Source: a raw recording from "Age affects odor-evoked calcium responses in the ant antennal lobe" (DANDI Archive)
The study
The authors image odour-evoked calcium signals in the antennal lobe of living clonal raider ants (Ooceraea biroi) and ask whether odour coding differs between young, nurse-like ants (about two weeks old) and older, forager-like ants (about two months old). Ants receive one of five general odorants, one of two alarm pheromones or paraffin oil solvent.

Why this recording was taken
It is one of many in that comparison, not chosen for what it shows. A 60-day-old worker is given 48% isopropanol, a general odorant, triggered from 2.4 to 7.4 s. GCaMP6s in Orco-positive olfactory sensory neurons reports calcium in their axons in the glomeruli. Right antennal lobe; up is lateral, right anterior, though the picture may be rotated or mirrored. Top row: mean of 4 planes 25-70 µm deep; bottom: mean of 4 planes 85-130 µm deep. Left: fluorescence; right: change from the mean of the first 3 volumes (dark grey none, brighter a rise, black a fall). 40 volumes, 1.21 s apart, 0 to 47.18 s; 0.385 µm per pixel. Only 8 of 33 planes are used. Planes are aligned in x and y only, so depth shifts can give flicker or mottling, and bleaching slow dimming.

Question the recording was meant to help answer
Does calcium in the lobe change around the isopropanol stimulus, and if so where, when and for how long?

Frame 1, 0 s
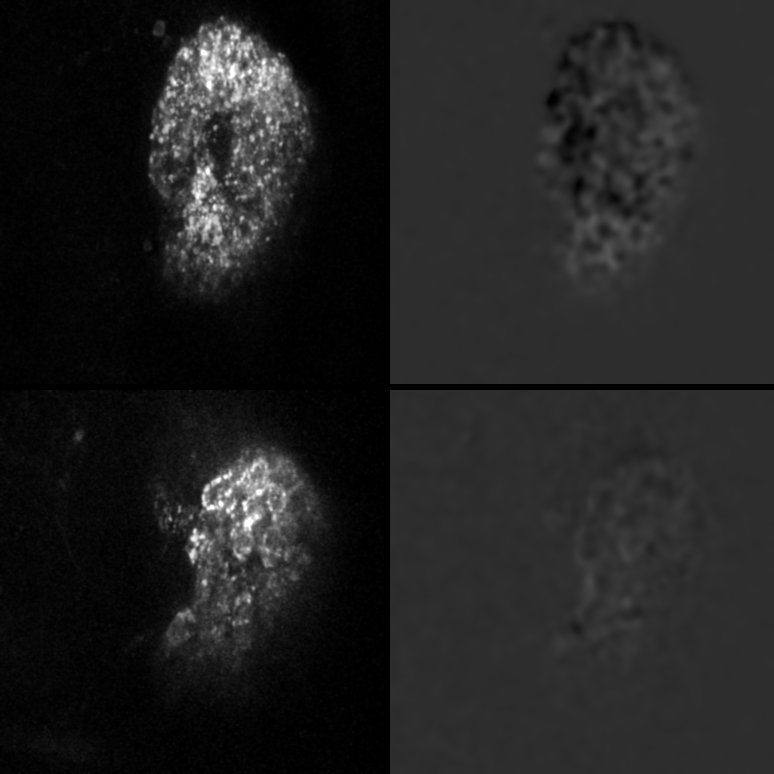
The antennal lobe is at rest, about 2.4 s before the isopropanol trigger. Olfactory sensory neurons in the antenna each typically express one odorant receptor together with the co-receptor Orco. Neurons sharing a receptor generally send their axons to the same glomerulus, where they synapse onto projection neurons and local interneurons, which are unlabelled here. Odour binding opens the receptor-Orco channel, spikes travel down the axon, and calcium enters the terminals, so GCaMP6s reports the lobe's input. Clonal raider ants have roughly 500 glomeruli, and in earlier work general odorants activated only small subsets of them.

Resting GCaMP6s already outlines the lobe. Shallow axons form a dense, punctate sheet around a dim pocket, probably a region with few Orco-positive axons. Deeper terminals trace rings, fitting the hymenopteran arrangement in which sensory axons end mainly in the glomerular rim.

No glomerulus stands out as active. The shallow change map mixes small falls, mostly along one flank, with rises at one end; this grain ignores glomerular borders and belongs to a volume inside the baseline, so slight depth movement is likelier than signalling. The deep map is nearly flat. The test is whether isopropanol raises calcium in discrete glomeruli of this forager-age ant, and for how long.

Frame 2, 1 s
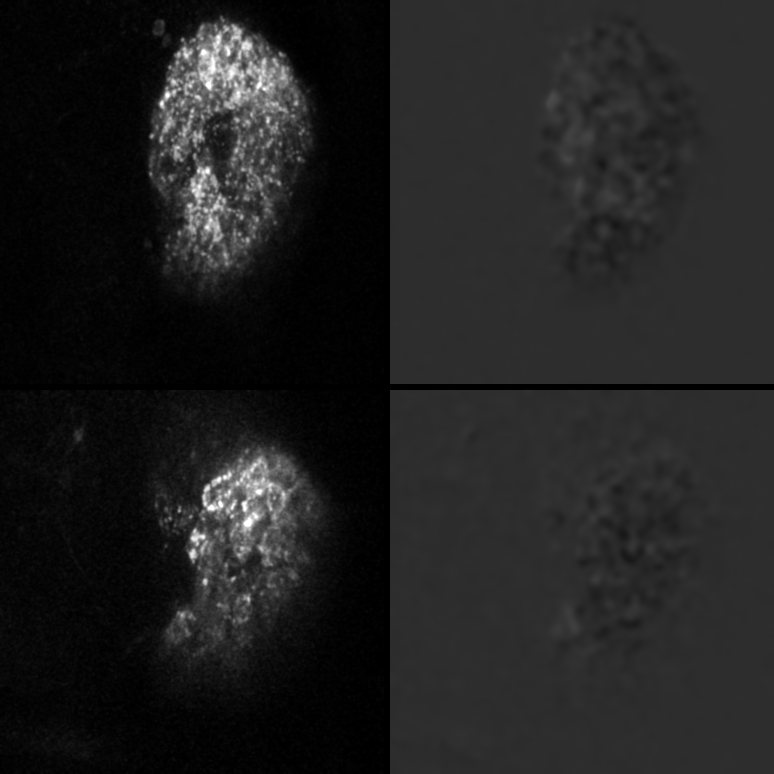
The lobe is still at rest, about 1.2 s before the isopropanol trigger, and its sensory axons show no sign of a calcium response. In the shallow layer, the flank that read low is now slightly above baseline, and the end that read high is slightly below. This volume belongs to the three that define the baseline, whose deviations must cancel, so some reversal is built in. Even so, the mottling still crosses glomerular borders and has weakened, which again fits tissue settling in depth better than spiking. GCaMP6s usually takes a second or more to decay after strong activity, so real firing would probably leave a steadier, glomerulus-shaped patch.

The deep terminals keep the same rings, with a faint overall dip and a slight rise in one glomerulus set apart on the lobe's margin. That rise is no larger than the flicker, so it sets a noise floor: an isopropanol response should exceed it and persist across volumes.

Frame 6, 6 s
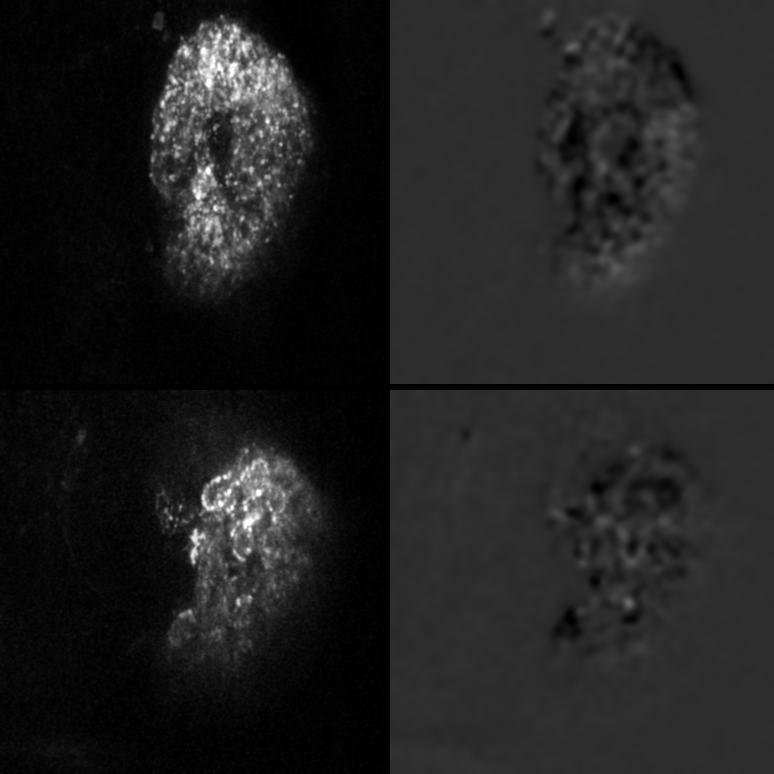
The lobe appears to have moved abruptly about 3.6 s after the isopropanol trigger, and a sensory response cannot yet be separated from that movement. For the first two volumes after the trigger, shallow Orco-positive axons stayed near the resting flicker, while a slight rise along the deep lobe's posterior margin came and mostly went. Then both depths changed together within one 1.2 s volume: falls scattered through the shallow axons, a rise along their nominally anterior flank and medial end, and fine rises and falls side by side in the deep terminals.

A deep glomerular ring became clearer while the set-apart marginal glomerulus dimmed, as if its axons were now cut at another level. Coordinated calcium loss across so many receptor types is less likely than a depth shift, perhaps from the ant's muscles contracting, whether spontaneously or in reaction to the odour.

The flank's broad rise fits no single glomerulus. In contrast, an oval shallow glomerulus between the dim pocket and the lateral tip is about 8% brighter than at rest. That is small beside the movement, but a rise that keeps this outline when the tissue returns to its earlier level would point to calcium.

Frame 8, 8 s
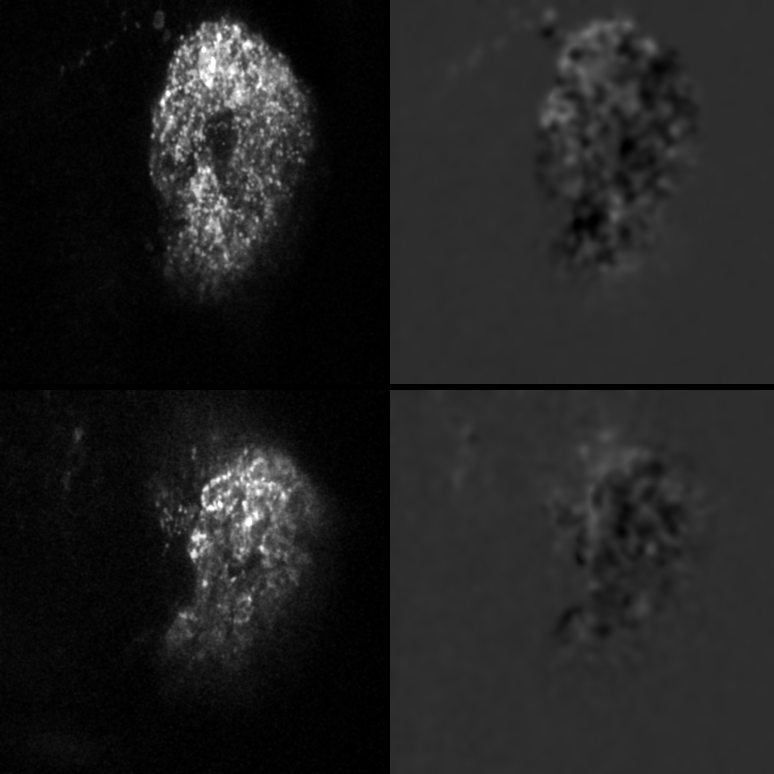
The lobe is still moving, but two shallow patches now brighten in a way that could be calcium entering odour-driven axons. At 7 s both depths briefly returned close to their resting pattern, and the nominally anterior flank's rise shrank, so that rise was probably movement. At that same volume the oval glomerulus between the dim pocket and the lateral tip, roughly 14 by 6 µm, was about 14% brighter than at rest with its outline unchanged. Axons on the posterior flank rose by a similar amount, and both stayed up at 8 s, about 1 s after the trigger ended. A rise that survives near-return to the resting level is what sensory input predicts and what a depth shift alone does not.

By 8 s the deep terminals had fallen broadly as their rings blurred and the set-apart glomerulus lost its outline. The shallow dim pocket widened and a thin strand outside the lobe came into clearer view. Successive shifts in depth explain those changes better than calcium. They also keep the two patches uncertain, especially the posterior one, which lies at the lobe's edge and has no clear glomerular border.

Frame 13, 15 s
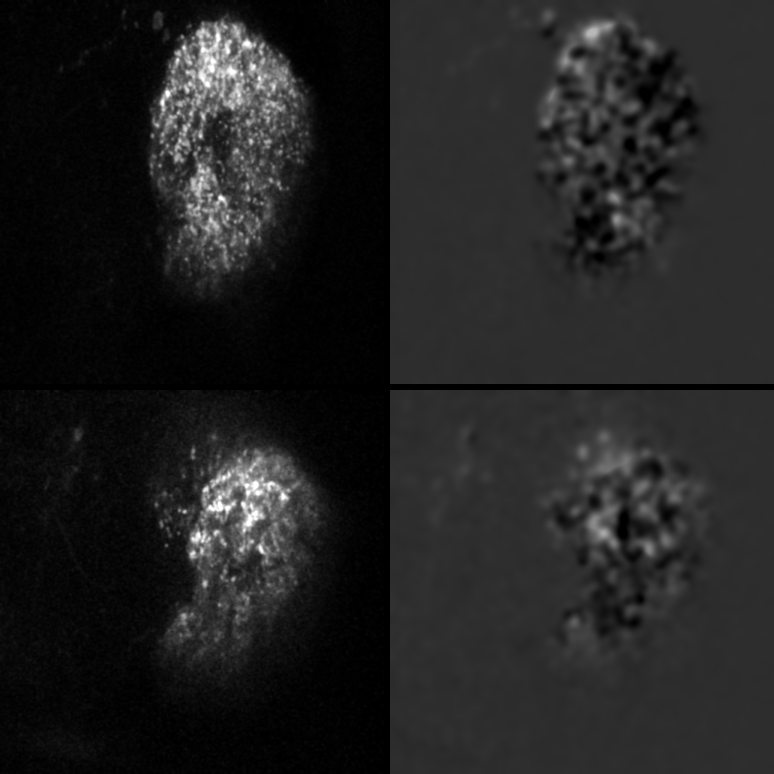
The lobe appears to be drifting slowly to a new depth while the two candidate odour responses pass their peak, now about 7 s after the isopropanol trigger ended. The oval glomerulus reached about 16% above rest near 10 s and is at about 10%. The posterior-flank patch peaked near 18% at 8-10 s and is at about 5%. A rise during the stimulus, a peak soon after it and a decline over several seconds suit GCaMP6s following a brief input. In carpenter ants, projection-neuron calcium also returns to baseline several seconds after a short odour pulse (PMC2841603). Drift could still contribute, since both patches are changing level.

The mosaic of rises and falls around them behaves differently. It strengthens volume by volume among the shallow axons after 8 s and in the deep terminals from about 11 s. Rises that keep growing, beside interleaved falls, fit tissue replacement better than firing. At the lateral tip a separate rise goes on strengthening, so it is probably part of this mosaic. In the deep layer, a clear ring of terminals near the lateral end loses its outline, and one deep rise directly abuts an equally strong fall, as expected when terminals at one level replace those at another.

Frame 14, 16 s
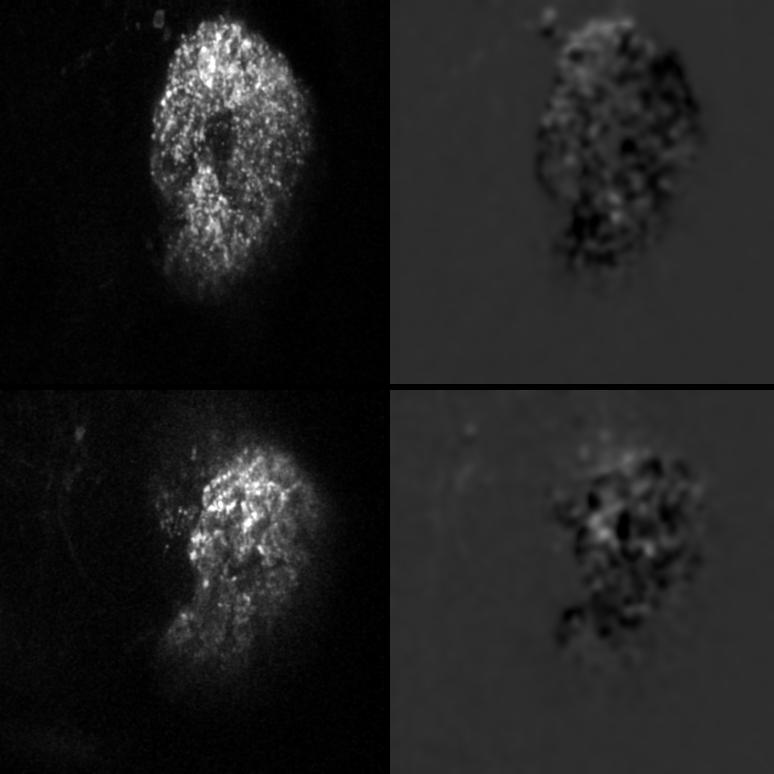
The lobe appears to have shifted part of the way back toward its resting depth, about 8 s after the isopropanol trigger ended, and the two candidate odour responses outlast the shift. Among the shallow axons, rises and many interior falls weakened together within one volume. Decay of GCaMP6s could explain fading rises, but not the simultaneous recovery of neighbouring falls; partial return in depth explains both. The lateral tip's rise weakened with them.

The oval glomerulus regained its resting outline yet stayed about 7% above rest, and the posterior-flank patch about 8%, although shallow axons on average had dimmed by about 3-5%. This strengthens the case that both contain lingering calcium, without excluding a small remaining tilt.

The deep terminals did not recover in the same way. Rises at their medial end gave way to falls, while the strongest central rise weakened but still abuts its persistent fall. Outside the lobe, a small body beside the shallow layer regained a clear hollow outline and a thin curved strand beside the deep layer became clearer, again pointing to tissue movement, probably with some tilt.

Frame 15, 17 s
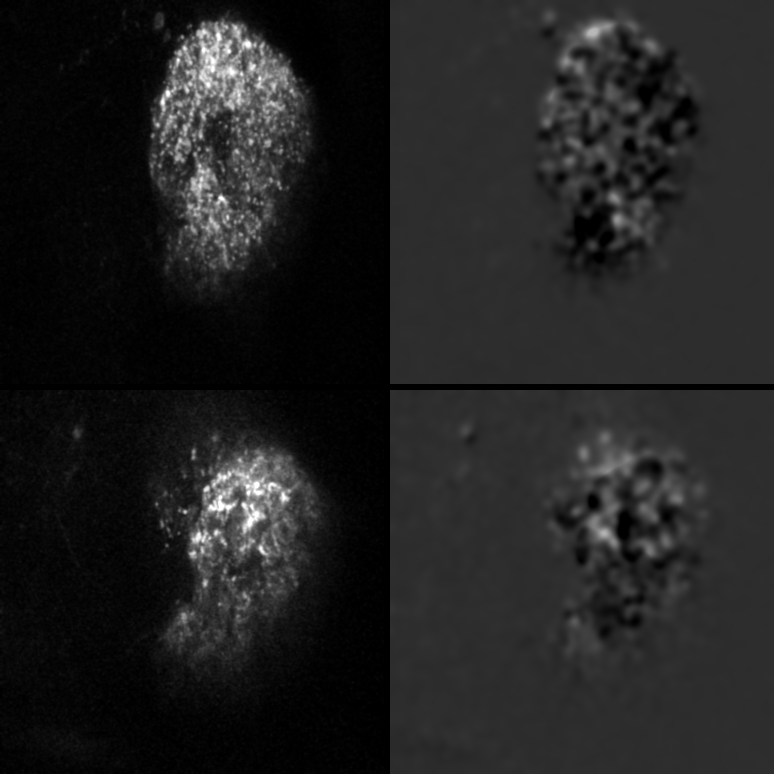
The lobe appears to have swung back from its 16 s position, about 9.5 s after the isopropanol trigger ended. The shallow mosaic regained its contrast within one volume: the lateral-tip rise strengthened, falls deepened at the medial end and along the nominally anterior flank, and a small rise grew beside the medial fall. GCaMP6s that was decaying after the odour should not rebound like this, and renewed firing would not deepen the falls, so the mosaic is movement.

The two candidate odour responses did not rebound with it. The oval glomerulus and the posterior-flank patch are now only about 2-5% above rest. Decay of calcium would do this, but the level being sampled changed too, so this step alone does not measure the decay.

In the deep layer, the medial tip reversed from fall to rise, while the central rise still abuts its fall. Near the lateral end, an arc-shaped loss now curves around a gain, probably because a glomerulus's axon-rich rim is being cut nearer its cap. Beside the deep lobe, the curved strand faded and a separate small body shows a paired gain and loss, so tissue there moved too.

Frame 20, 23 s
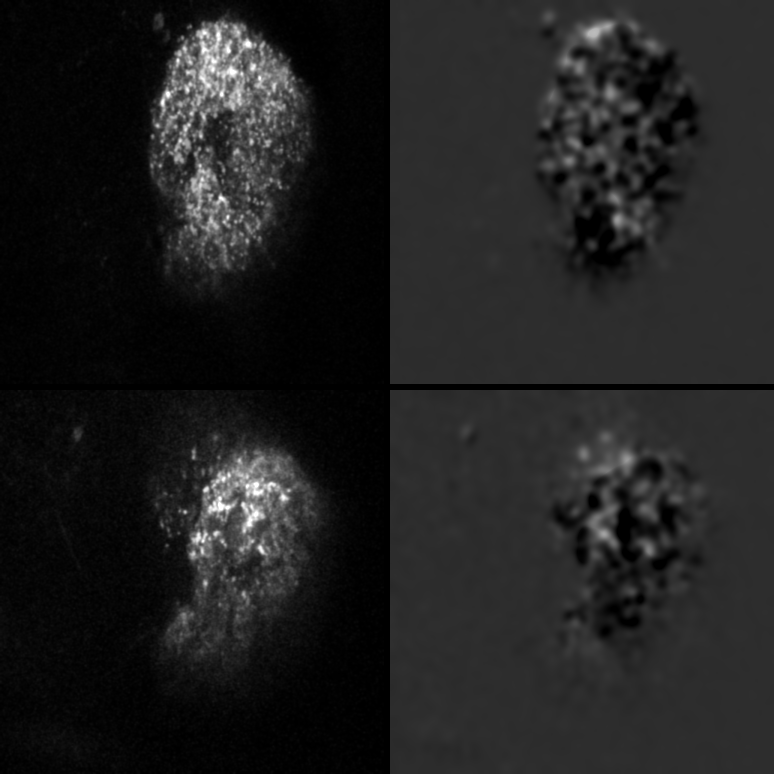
The lobe has largely settled at its displaced level, and about 16 s after the isopropanol trigger ended the two candidate odour responses are gone. The oval glomerulus has drifted back to rest and the posterior-flank patch to slightly below it, in step with the slow dimming of the whole shallow lobe. If they were calcium, the terminals cleared it within roughly 10-15 s of the stimulus.

At both depths the mosaic from 17 s holds nearly unchanged for five volumes. The shallow lateral-tip rise stays beside the medial and nominally anterior falls, and the deep central rise still abuts its fall. Sustained firing could hold the rises up, but not the interleaved falls, so a fixed depth offset fits better. Steady persistence is therefore weak evidence for odour input in this recording.

Small movements probably continue: an arc-shaped loss at the deep medial tip strengthens and weakens between volumes. Falls in the deep medial half broaden slightly, through slow drift or perhaps bleaching. A weak tonic response could still be hidden.

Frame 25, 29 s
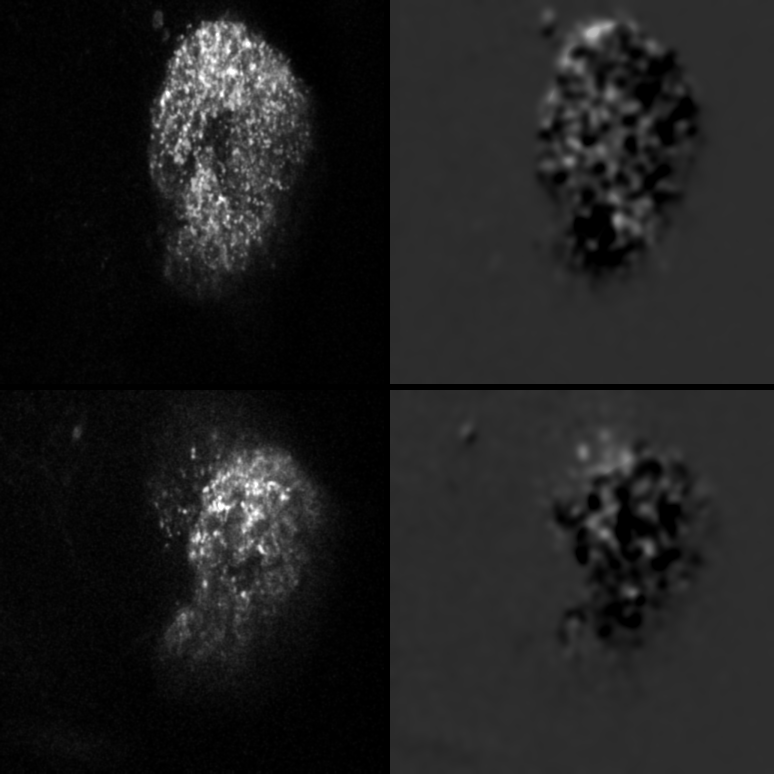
The lobe stays at its displaced level but is still changing slowly, about 22 s after the isopropanol trigger ended, and no new odour response has appeared. In the shallow layer, the lateral rise and the medial and nominally anterior falls keep their places, with the medial fall slightly broader.

The deep terminals change more, losing about 10% of their fluorescence after 24 s while the shallow axons lose only about 2%. The central rise shrinks and dims while the falls around it deepen and merge. The fading rise could be read as calcium clearing from active axons, but clearance would not push neighbouring terminals further below baseline. Bleaching, slow depth drift or a mixture does both, and the difference between layers favours some drift. Beside the deep lobe the curved strand fades and the small body's paired gain and loss sharpens in the last two volumes.

One tiny spot in the deep medial half does the opposite. It brightens at 24 s and stays bright, standing out among the falls. It is smaller than a glomerulus and appears long after the stimulus, so a bright varicosity entering the sampled planes is likelier than odour input. Rises at the deep lateral end largely persist.

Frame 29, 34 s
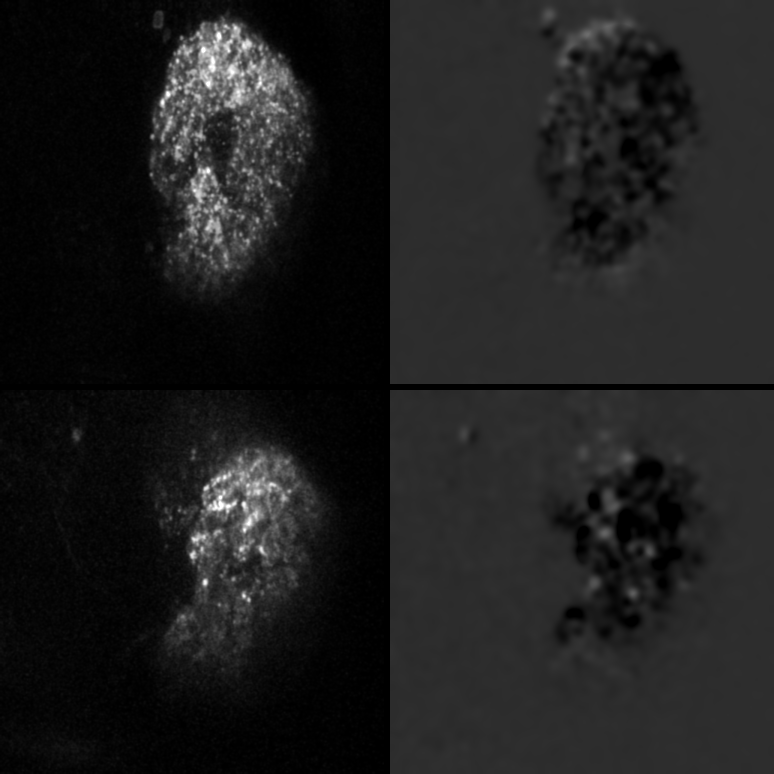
The lobe appears to have jerked back most of the way toward its resting depth, about 26 s after the isopropanol trigger ended. For three volumes after 29 s the shallow mosaic barely changed while the deep terminals kept dimming. Then the shallow mosaic collapsed within one volume: the lateral rise and the rise beside the medial fall nearly vanished, the medial fall shrank, and the dim pocket regained its sharp border. Rises and falls across so many receptor types would hardly cancel together through calcium changes, so this strongly supports movement as the mosaic's cause.

This volume also gives a comparison with 16 s, because the shallow axons sit near the same level. Since then the oval glomerulus and the posterior-flank patch have each dimmed by about 16 percentage points, against about 5 for the lobe as a whole. Loss of calcium after a real response would explain that difference, though a residual tilt cannot be excluded.

The return is incomplete. Deep terminals keep many falls, small central rises reappear, and the arc-shaped loss at the medial tip deepens. Outside the lobe, the small shallow body is clearly hollow and the curved strand is clearer, resembling 16 s. Shallow axons now sit mostly below baseline, probably from bleaching plus residual offset.

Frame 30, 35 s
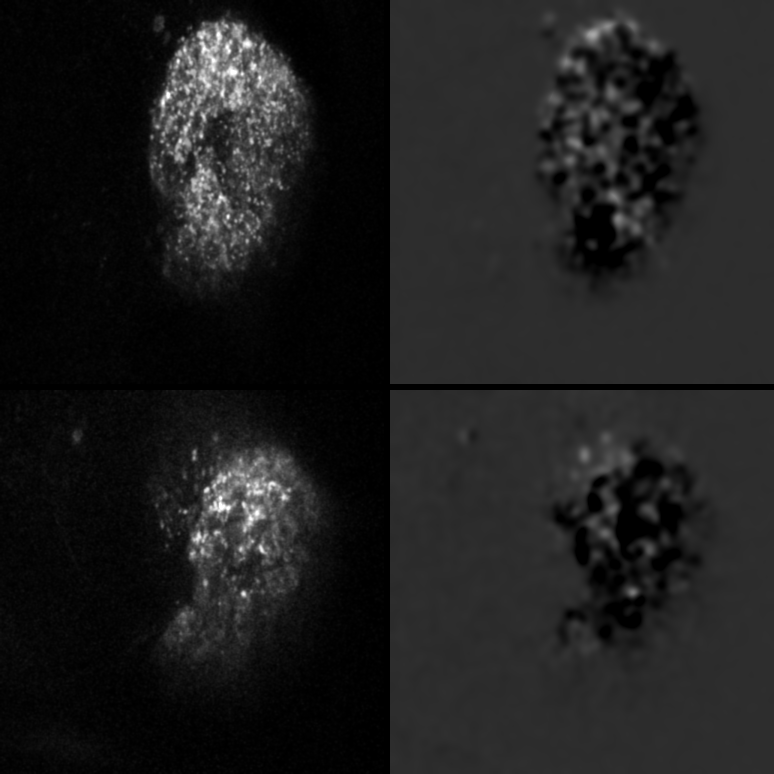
The lobe has swung back to its displaced level within one volume, about 28 s after the isopropanol trigger ended, so the near-return at 34 s was a brief excursion, much like 16 to 17 s. Among the shallow axons, the lateral rise, the broad medial fall and the rise beside it reappear in their former places, while the dim pocket loses its sharp border. Fresh firing could brighten some terminals, but it would not deepen the neighbouring falls or restore the same mosaic, whereas returning to the same level would do both.

The deep terminals shift too: several central rises shrink as falls merge, and the medial tip's arc-shaped loss weakens. Outside the lobe, the small body loses its hollow outline. A brief muscle contraction in the ant probably moved the brain, though none is visible here. No late odour response can be separated from this movement.

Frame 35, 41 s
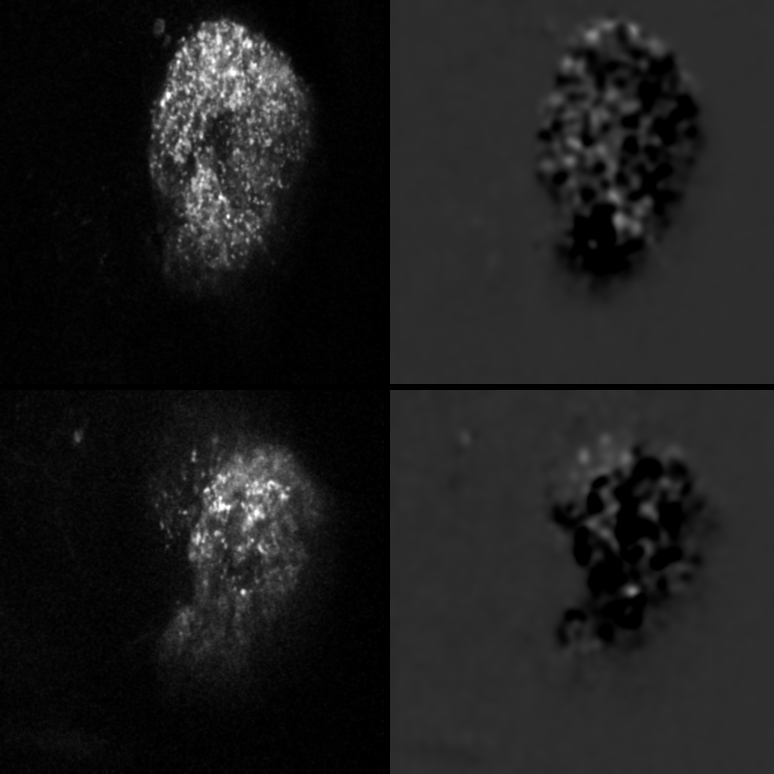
The lobe is mostly holding its displaced level, and about 34 s after the isopropanol trigger ended its sensory axons show no late odour response. Among the shallow axons, the lateral rise, the medial fall and the rise beside it keep their places. From about 36 to 39 s several shallow rises dimmed gradually, including the one beside the medial fall, and over the next two volumes they recovered. This looks like a smaller and slower version of the 34 s excursion. Neighbouring falls changed with the rises, so a movement in depth explains it better than firing.

The slower trend is loss. The medial fall ends slightly broader, the deep falls deepen and merge further, and the arc-shaped loss at the medial tip strengthens. Bleaching and slow depth drift probably both contribute; calcium clearing alone would not carry so many terminals below rest.

The tiny bright spot in the deep medial half keeps brightening against this trend, without spreading to the rest of any glomerulus. The small body beside the shallow lobe looks hollow even while the lobe stays displaced, so its outline is only a rough guide to lobe depth.

